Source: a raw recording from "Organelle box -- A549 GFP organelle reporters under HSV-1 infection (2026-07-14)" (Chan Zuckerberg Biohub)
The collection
Live A549 human lung adenocarcinoma cells, each well carrying one GFP-tagged organelle marker, were filmed uninfected or after adding mCherry-tagged herpes simplex virus 1 (HSV-1) at MOI 3, to follow organelles during infection. With this marker there are 18 uninfected fields (wells A5, B5) and 32 infected fields (C5, D5).
This movie: one uninfected control field. Top left: GFP-tagged PNPLA2, a marker for lipid droplets, as the archive's maximum projection, which may not span the cells' whole depth. Top right: label-free phase, one plane. Bottom left: the channel for the virus's mCherry, which fills infected cells, one plane; no virus was added here. Bottom right: Hoechst (DNA), one plane. Spinning-disk confocal, 0.351 µm per pixel. Only 7 frames, at 0, 3, 6, 9, 12, 15 and 18 h after virus was added to the infected wells, so cells can move, divide or detach unseen between frames. Fluorescence is reduced in size and shown at gamma 0.7 with fixed contrast; the brightest parts can saturate. Bleaching, drift and focus are uncorrected. Fields of one well may overlap and are not independent replicates. The field was not chosen for what it shows.
Question: what do the PNPLA2-GFP signal, the cells and their nuclei look like over 18 h without virus, as a baseline for the infected wells?

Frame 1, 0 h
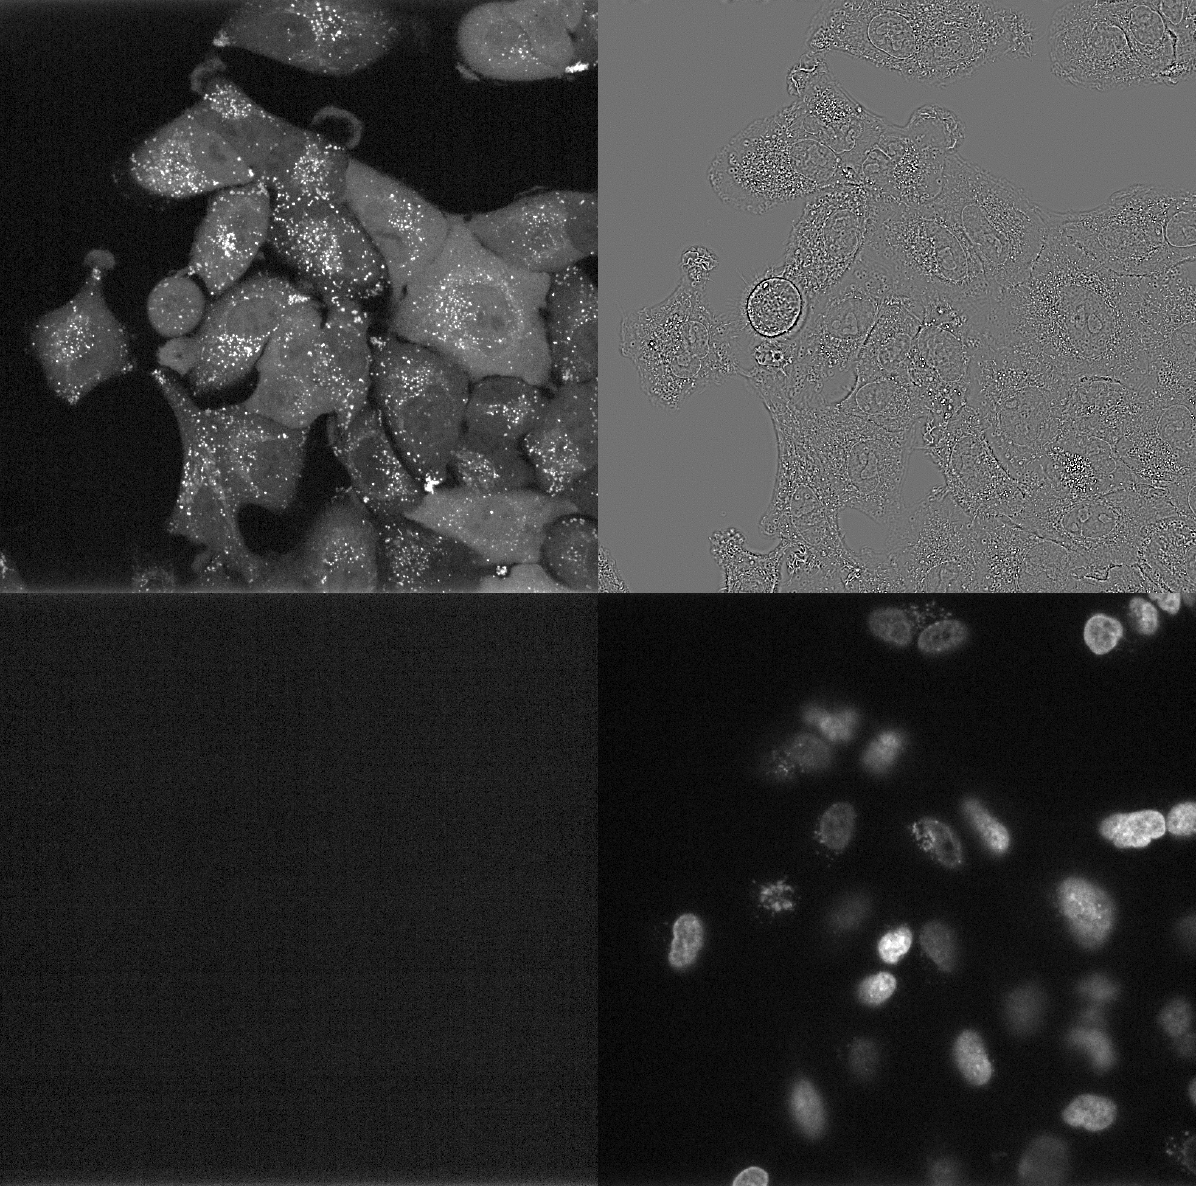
These A549 lung carcinoma cells carry GFP on PNPLA2 (ATGL), the lipase known to start triglyceride breakdown at the lipid droplet surface. Droplets store neutral lipid, and the enzyme is known to exchange between their coats and other pools. The cells show both states here: many bright puncta, often crowded near the nucleus, which are probably PNPLA2 on droplets, over a diffuse signal that is probably unbound or membrane-associated protein. Cells differ in both, so expression or lipid content varies before any treatment.

The cells form a subconfluent, mostly spread and attached sheet with open edges where some extend protrusions. One cell beside the sheet has rounded up; its PNPLA2 is mostly diffuse, and its Hoechst signal is a cluster of specks rather than a smooth nucleus. It may be entering mitosis or dying, and one frame cannot decide. Most other nuclei are oval and intact, with differences in brightness partly reflecting the single focal plane. Several cells also have Hoechst specks outside the nucleus, possibly dye trapped in acidic organelles.

The mCherry channel shows no cell signal, as expected without virus. The following 18 h will show how much droplet labelling, cell shape and nuclei vary on their own, against which infected wells can be judged.

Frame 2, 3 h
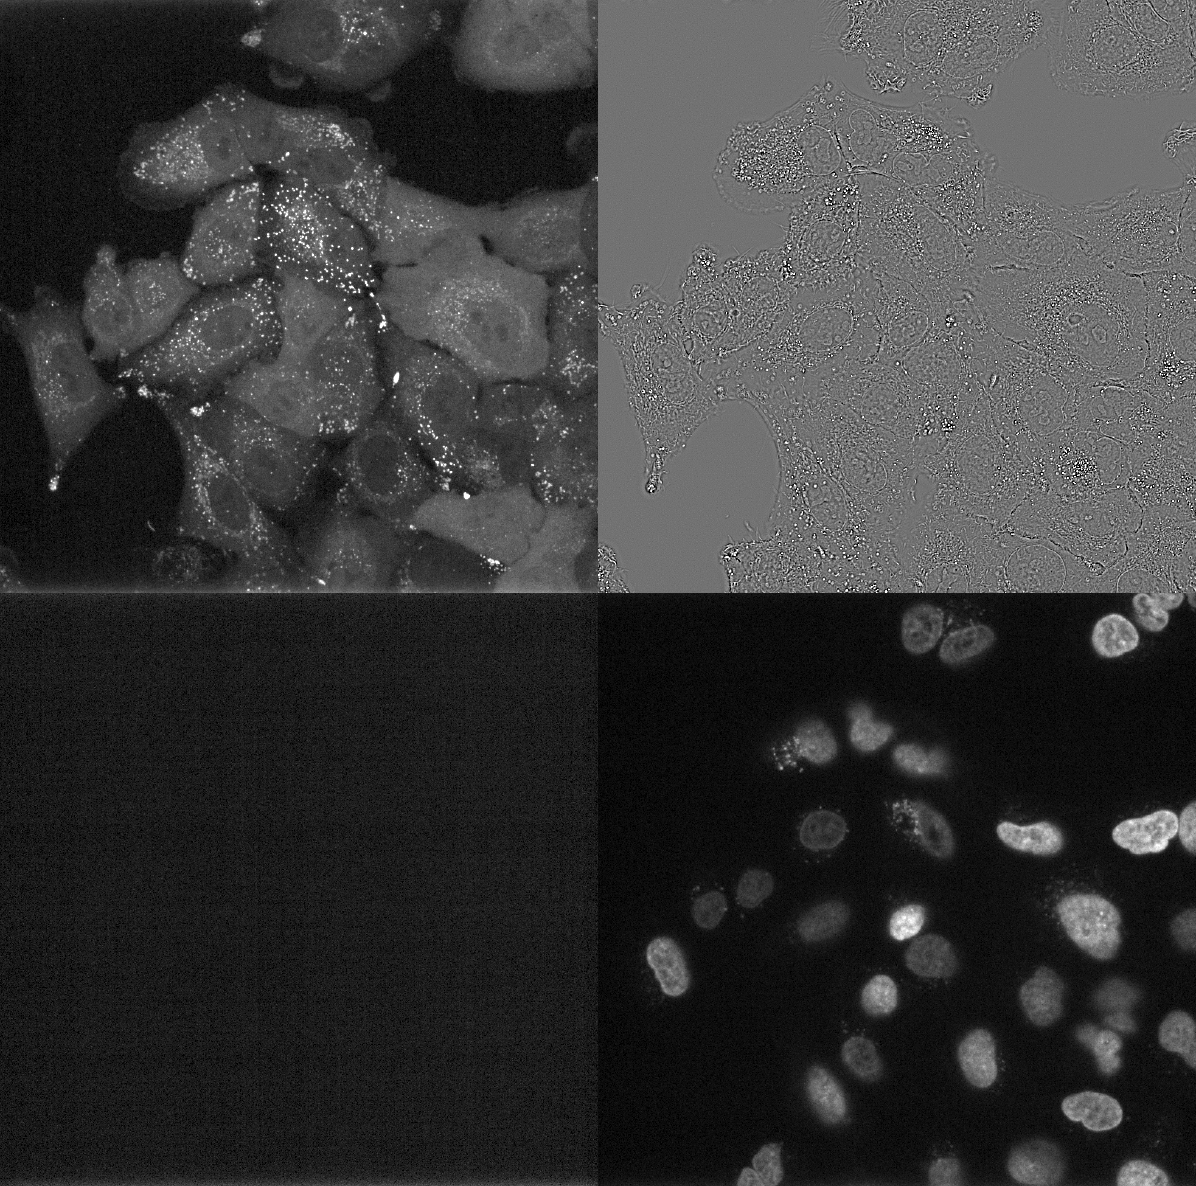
The rounded cell most likely completed mitosis between frames: where it stood beside the sheet, two spread cells now lie together, with small, smooth, similarly dim nuclei. This favours division over the death considered at 0 h, although the split itself went unseen. The earlier Hoechst specks may have been condensed chromosomes or dyed vesicles; a few specks still surround the daughter nuclei.

PNPLA2 puncta have thinned across the field: bright ones have fallen by almost half per cell area, with a strong loss in the large cell in the sheet, while one of its neighbours stays densely dotted. Some bright puncta now line cell margins. Droplet consumption or release of PNPLA2 from droplets could explain the drop. The diffuse signal has dimmed too little to account for it alone, but nuclei are also sharper, so a focus shift may contribute.

The sheet remains healthy and motile: cells have spread into small gaps, and the isolated cell has elongated and now reaches its neighbours. The mCherry channel remains empty, so all this variation occurs without virus.

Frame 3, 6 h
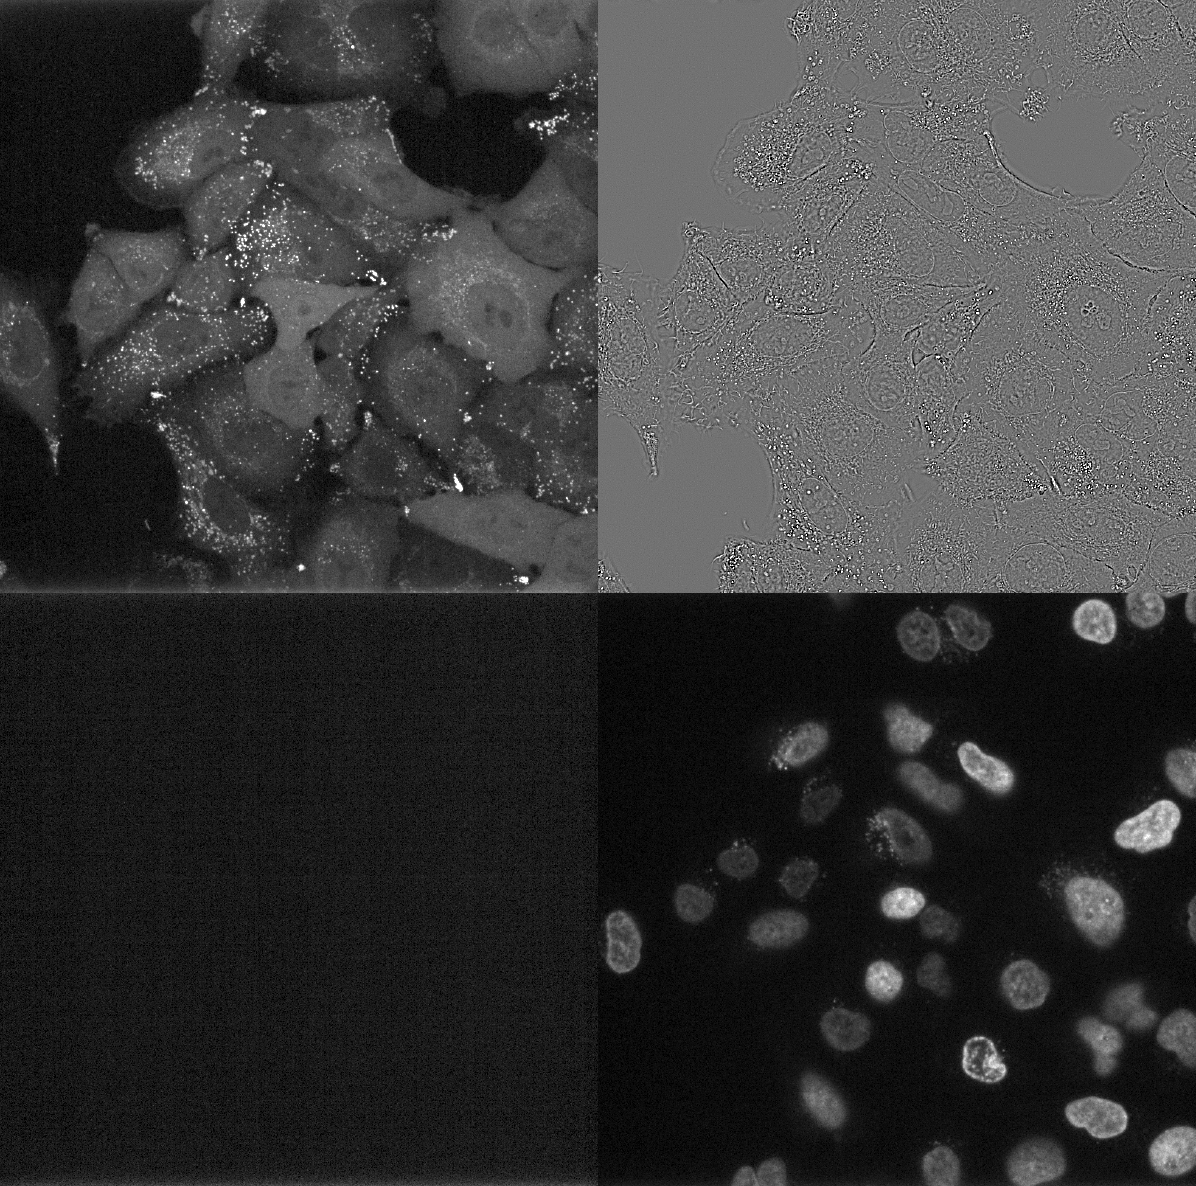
Two cells probably divided during this interval. In the middle of the sheet, two single dim nuclei have each been replaced by two smaller dim nuclei in separate spread cells, though neither mitosis was caught. The earlier daughter pair stays together with a clear border between them. Lower in the sheet, one smooth nucleus has become smaller and notched, with Hoechst concentrated in bright clumps and along its rim. This could be prophase condensation or early apoptosis; its cell remains spread, so the next frame should help.

PNPLA2 puncta have regrouped: the most densely dotted cell now holds many at one side, and others gather at cell ends and borders. Transport or cell reshaping could do this without changing lipid content. The large cell stays mostly diffuse.

The cells also keep migrating. The isolated cell has moved away from the neighbours it touched at 3 h, trailing a thin tail, and another cell now forms a smooth, concave free edge. With mCherry still absent, division, movement and droplet rearrangement all belong to the baseline.

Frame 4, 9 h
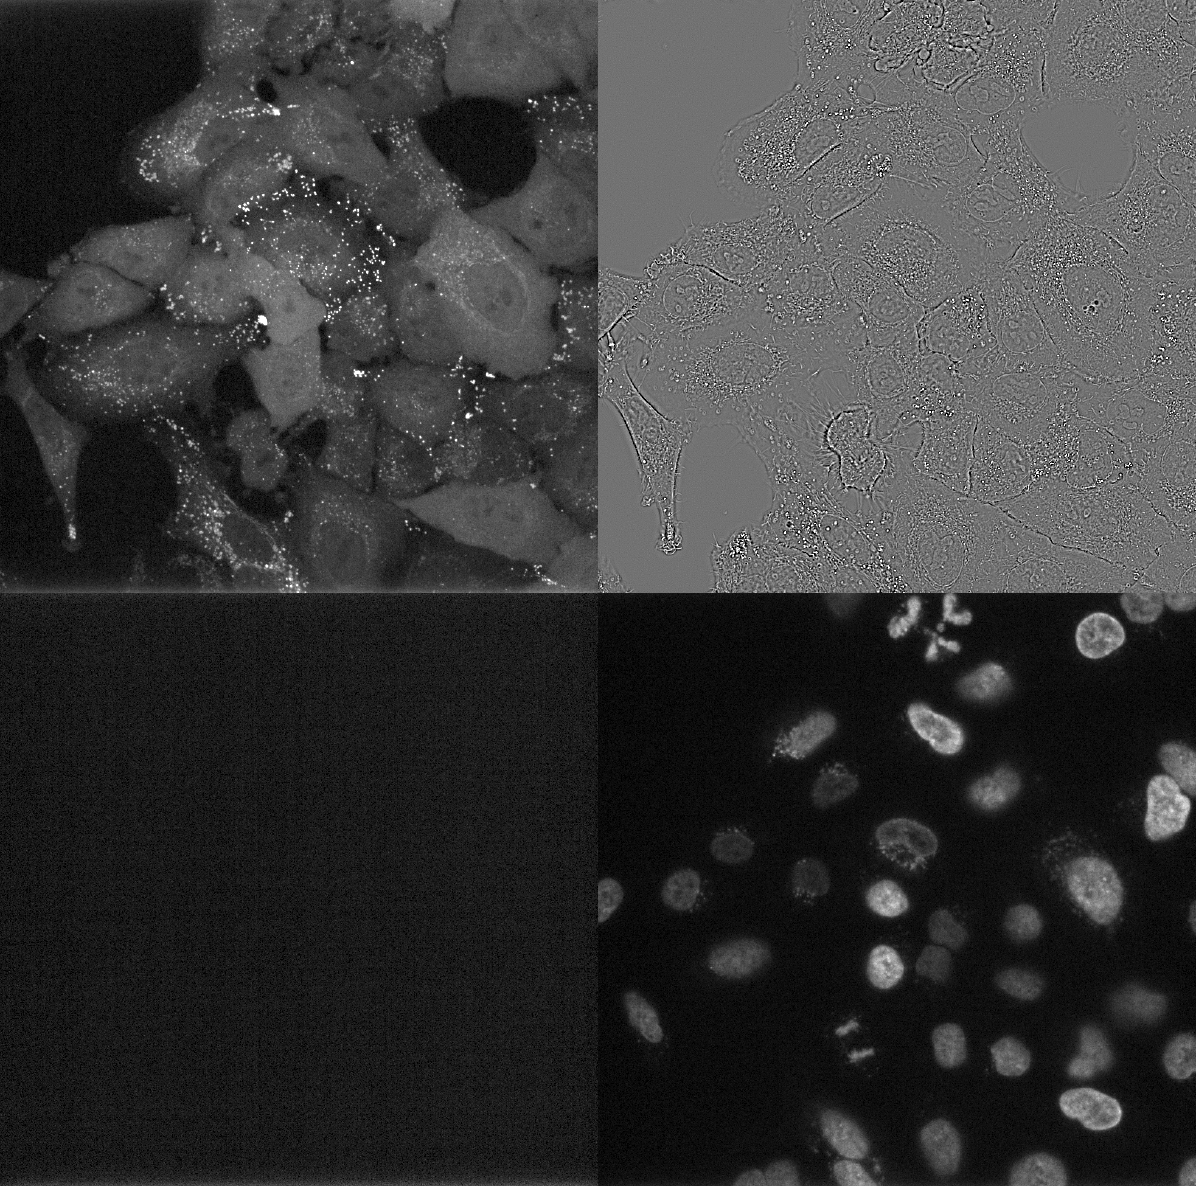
Division now dominates this interval. The notched, clumped nucleus seen at 6 h was most likely in prophase: two smooth, smaller nuclei in neighbouring spread cells now lie there, which argues against apoptosis. Beside them, another cell is in anaphase, with two parallel chromatin bars separating inside a contracted body still tethered by retraction fibres. Just below the large diffuse cell, one broad nucleus has been replaced by two smaller ones in separate cells, so a further division probably passed unseen.

At the sheet's upper edge, where two nuclei lay side by side at 6 h, chromatin now forms three separated groups with fragments left between them, and the cell surface is lobed. This is probably a multipolar anaphase in a binucleate cell, and the lagging chromatin may leave aneuploid daughters or micronuclei. Aberrant nuclei can therefore arise without virus.

PNPLA2 stays mainly diffuse in the anaphase cell. In the most densely dotted cell, puncta have spread from one side into a peripheral arc, suggesting droplet redistribution more than loss. Neighbours have narrowed the upper gap into a rounded hole. mCherry remains absent.

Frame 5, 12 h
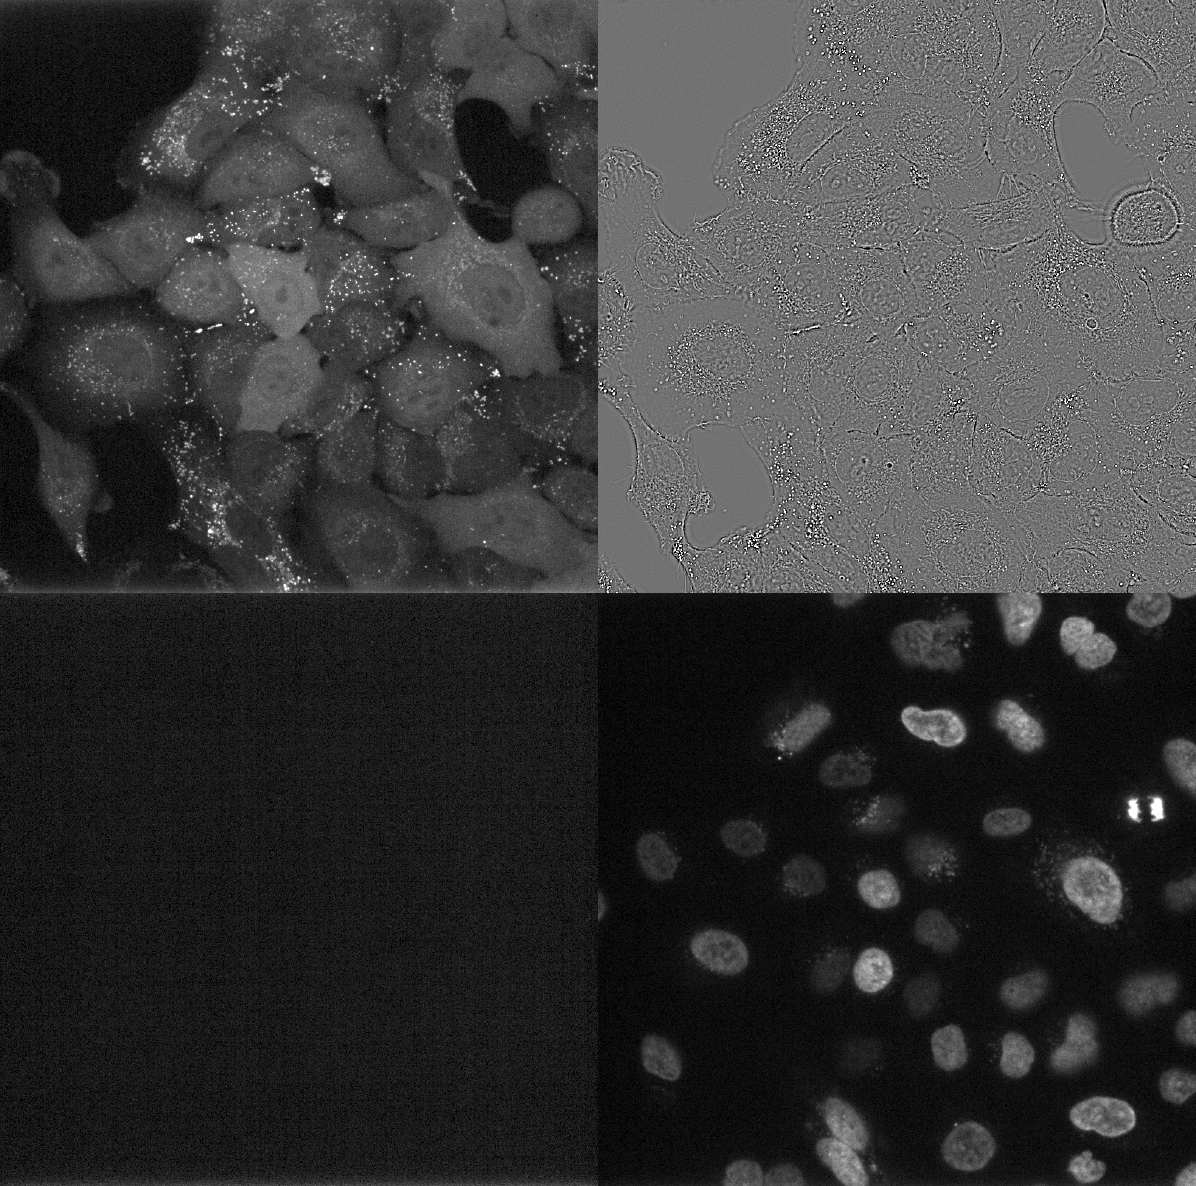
The multipolar mitosis seen at 9 h probably failed to separate its chromatin into daughters: one large, spread cell now lies there with a dim, multilobed nucleus and fragments beside it. The three chromatin groups likely re-formed nuclear envelopes close together after cytokinesis failed, giving a polyploid cell without virus.

Normal division continues. The contracted anaphase cell appears to have yielded two spread daughters with faint nuclei, helping fill the adjacent gaps. Next to the rounded hole, the cell with the bright, lobed nucleus has rounded up and is in anaphase, with two compact chromatin plates and mostly diffuse PNPLA2. On the hole's upper side, a single round nucleus has become two abutting ones, probably from another unseen mitosis, and PNPLA2-bright cytoplasm there now pushes a process into the hole.

The most densely dotted cell has probably divided too, since two dim nuclei replace its large one. Both presumed daughters contain PNPLA2 puncta, so droplets were likely shared between them, lowering the load per cell without requiring lipolysis. In the large cell at the left edge, puncta now surround the nucleus, while its neighbour extends a ruffled leading edge into open space. mCherry remains absent.

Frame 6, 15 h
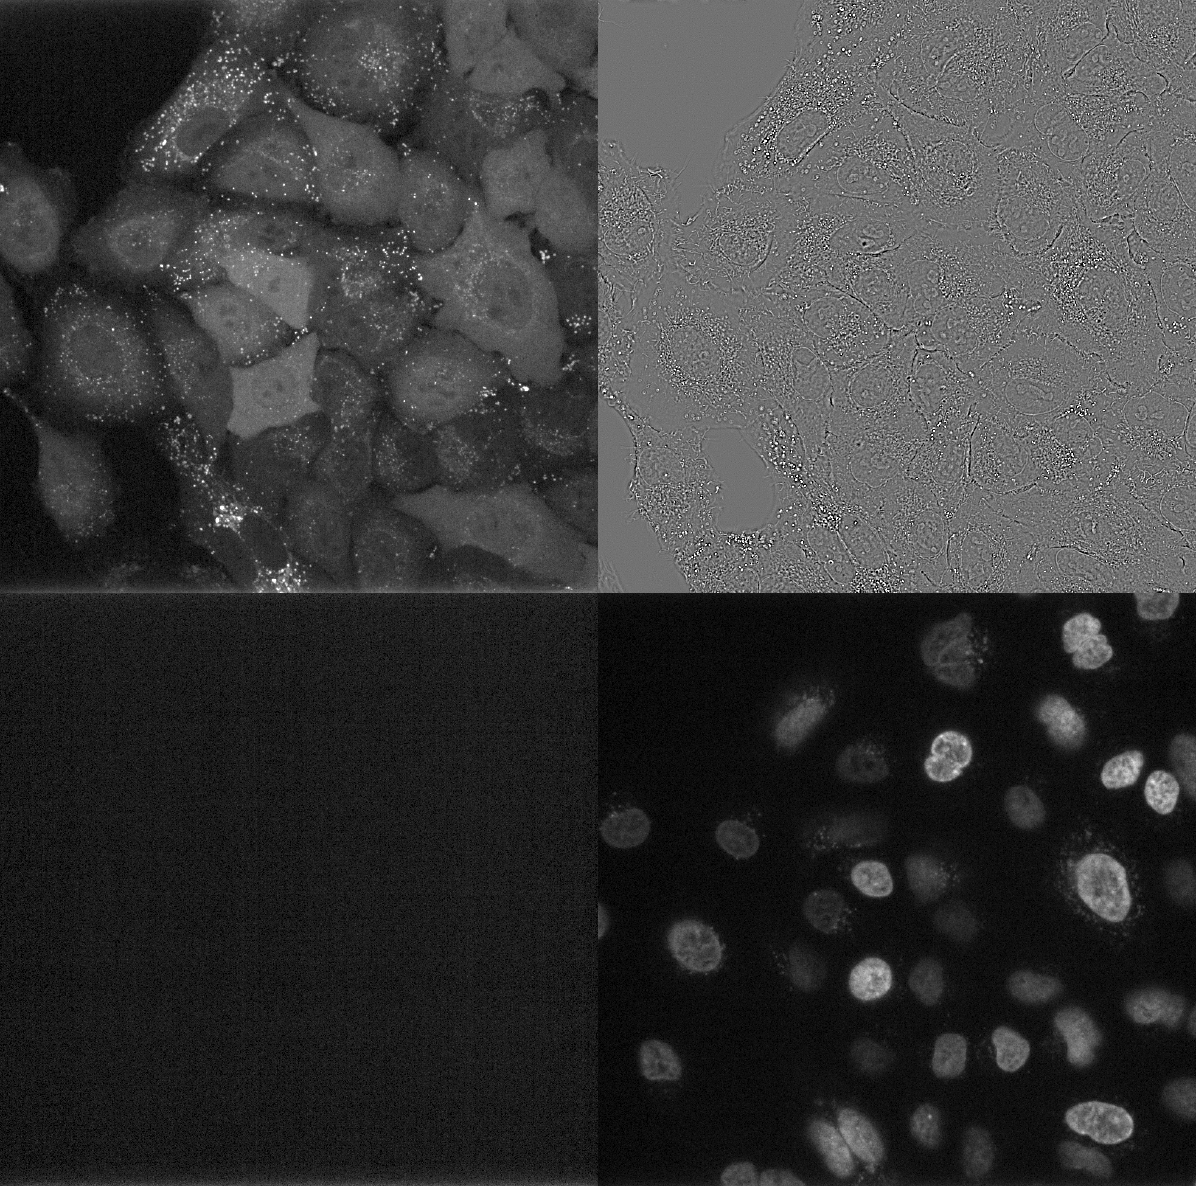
The anaphase cell beside the rounded hole has completed a normal division. Two smooth, separate nuclei now sit in spread daughters whose PNPLA2 stays mostly diffuse, and the hole has closed, probably as the daughters and their neighbours spread into it. Low in the sheet, one large nucleus has been replaced by two smaller, dim ones in adjacent narrower cells, probably after another unseen division.

The cell from the failed multipolar mitosis survives without splitting. Its nuclear lobes have drawn into one creased mass with specks beside it; the bright creases may be infolded envelope or abutting lobes. Nearby, a two-lobed nucleus has a bright rim and clumps, possibly early condensation.

In the large left-edge cell, PNPLA2 puncta have spread from the nucleus into the cytoplasm, suggesting redistribution rather than clear loss. The cell with the ruffled leading edge has advanced into open space, separating from its neighbour. With mCherry still absent, all of this remains baseline behaviour.

